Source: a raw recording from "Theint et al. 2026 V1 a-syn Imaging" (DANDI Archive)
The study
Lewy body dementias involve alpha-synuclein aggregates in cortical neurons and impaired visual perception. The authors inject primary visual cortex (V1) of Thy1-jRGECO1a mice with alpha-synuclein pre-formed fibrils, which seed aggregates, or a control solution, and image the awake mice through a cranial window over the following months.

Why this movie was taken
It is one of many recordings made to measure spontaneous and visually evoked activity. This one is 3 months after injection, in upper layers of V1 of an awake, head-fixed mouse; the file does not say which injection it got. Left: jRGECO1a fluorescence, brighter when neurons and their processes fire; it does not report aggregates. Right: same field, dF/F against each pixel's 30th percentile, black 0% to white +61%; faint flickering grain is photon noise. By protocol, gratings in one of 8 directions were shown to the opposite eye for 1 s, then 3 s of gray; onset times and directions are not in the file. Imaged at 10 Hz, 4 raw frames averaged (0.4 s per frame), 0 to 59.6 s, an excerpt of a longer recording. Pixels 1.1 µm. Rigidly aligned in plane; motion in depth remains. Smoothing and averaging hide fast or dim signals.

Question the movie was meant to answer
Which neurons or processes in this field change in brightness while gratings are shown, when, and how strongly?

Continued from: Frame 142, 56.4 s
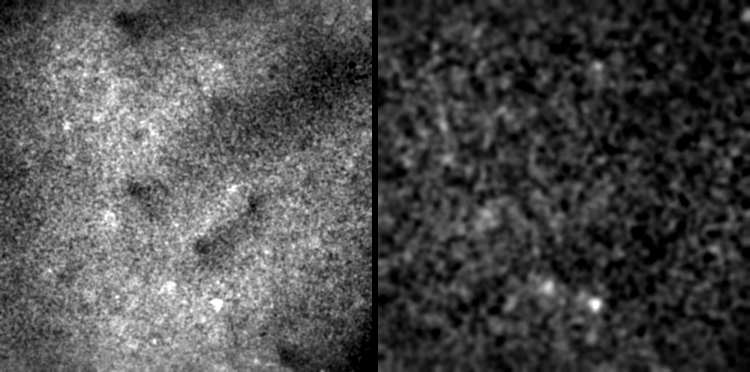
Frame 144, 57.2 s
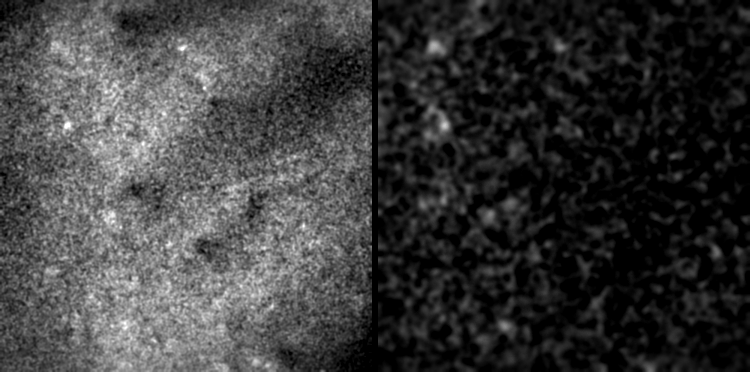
The neuropil stays raised until 56.8 s while activity spreads among small neurites or boutons, and then most of the signal collapses. At 56.8 s the two lower-field sites are already weaker, consistent with calcium extrusion. Two more light up below and to their left, and the lower of the left pair reaches the top of the dF/F scale. Staggered onsets during a shared rise suggest separate parent neurons responding at different times to common input, most likely the grating, given the regular 4 s timing. The same left site joined the rise at 24.8 s, 32 s earlier.

By 57.2 s all four lower sites have lost most of their signal and the neuropil is at or below baseline across much of the centre and right. The left site persists more weakly, with its upper partner above it, so firing or residual calcium probably remains there. A collapse about a second after the rise began is expected at the end of a 1 s grating with this fast sensor, and the vessels and texture give no sign that the tissue left the plane.

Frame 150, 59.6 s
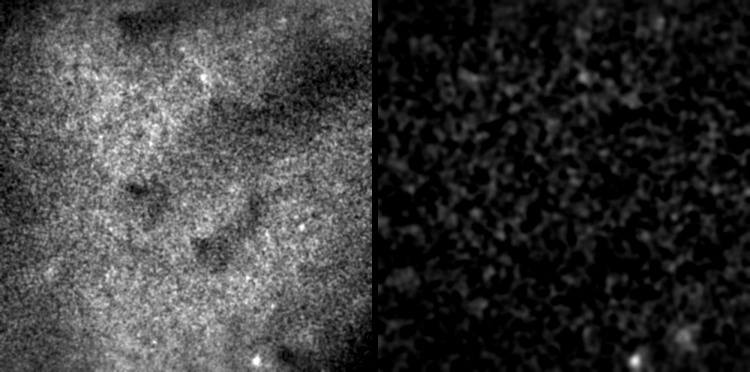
Several small neurites or boutons fire just as the field-wide response ends, and the neuropil then falls into another trough. At 57.6 s a near-top site and a lower-left one reach high dF/F together, with a weaker lower-right site. The lower-right signal is gone by 58.0 s. The near-top site fades over two frames, while the lower-left one decays more slowly, suggesting longer firing or calcium clearance.

At 58.4 s the whole field is about 10% below baseline, 2 s after the 56.4 s rise. Falls at this place in the cycle have recurred, so a trough after the grating is plausible; its depth may include arousal, blood absorption or slight movement. A short process in the upper right corner nevertheless stands out and is probably active, as it often is in the gray interval. By 59.6 s the neuropil is near baseline and only a bottom-edge site, intermittently visible since 57.6 s, is strong; it is the one that fired from 51.2 to 52.0 s.

The near-top and lower-left pair also fired together at 49.6 s, and the near-top site at 26.4 s. Both again appear late in the response, which suggests a shared late or offset input, or branches of related neurons. Directions remain unknown, so spontaneous firing is not excluded for these two.

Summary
In this upper-layer V1 neuropil, spiking and synaptic input raise calcium in fine axons and dendrites, and jRGECO1a brightens until calcium is extruded. Few if any cell bodies are visible, so the active units are probably boutons or neurites. The diffuse neuropil rises and falls with a 4.0 s rhythm, the grating cycle: it steps up near 0.4 s of each cycle in 14 of 15 cycles, stays raised for about 1.2 s, and sinks to a trough 2.0 to 2.4 s into the cycle, an average swing of about 8%. Small sites fire on top of this, usually for 0.4 to 1.2 s, in sets that change from cycle to cycle and return. The left pair, between-vessel and bottom-edge group fired near 4.8, 8.8, 20.8, 41 and 52.8 s; left-vessel sites at 12.8, 28.4 and 44.8 s; the lower-right site at 0.4, 16.4 and 48.4 s. Other sites, such as the upper right corner, fired mainly between rises. The deepest field-wide lows were at 39.2, 32.0, 58.4, 30.0, 50.4 and 46.4 s. Vessels and fine texture kept their form in them, so depth motion is not evident, though small optical or movement effects are not excluded. No lasting trend in activity was evident.

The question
Largely, by inference. The movie shows which small processes brighten and when, with the strongest reaching or exceeding the +61% display limit; neuropil rises reach about 5 to 16%. Although onsets are not in the file, the 4.0 s rhythm exceeds what chance fluctuations with the same smoothness give (p about 0.002 over all periods), and the rise scales with local fluorescence, so stray light from the screen is unlikely. In other mice, V1 neuropil responds reliably and coherently to gratings (PMC5519560). The pattern of active sites in the first 0.4 to 1.6 s of a cycle resembles the pattern 32 s later (mean correlation 0.33, not reached in 20,000 shuffles of cycle order), and more weakly that 16 s later (0.12), while cycles 8 or 24 s apart are opposed. Eight directions in a fixed order of 45 degree steps would give exactly this in orientation-selective processes, with some preference for direction. The order itself is inferred, so absolute preferred directions cannot be named. Activity between rises does not repeat at 32 s and may be spontaneous or offset-driven. The injection's effect cannot be judged from one recording of unknown treatment.

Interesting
1. The upper right corner site fired in bouts at 10.4, 14.0, 26.4, 34.8 and 54.8 s, mostly 2.0 to 3.2 s into the cycle and never in its 0.8 to 1.2 s response window. It may respond to grating offset or be suppressed by gratings. Confidence is moderate. Stimulus-triggered averages over the full recording, with logged onsets, would test this.

2. Two neighbouring bottom-edge sites behave differently: one fires with the left pair in the grating response, near 4.8, 8.8, 41 and 52.8 s, while the other fires mainly late in the cycle or between rises, from 51.2 to 52.0 s and near 58 to 59.6 s. Different parent neurons are likely. Confidence is moderate. Tracing them in a z-stack and correlating raw 10 Hz traces would test it.

3. The neuropil falls below its baseline about 2 s into most cycles, and unusually far at 39.2 s, off the cycle. Suppression after a grating, arousal, blood absorption or slight movement could each contribute. Confidence in any one cause is low. Pupil and running records, a calcium-independent fluorophore and gray-screen periods would separate them.

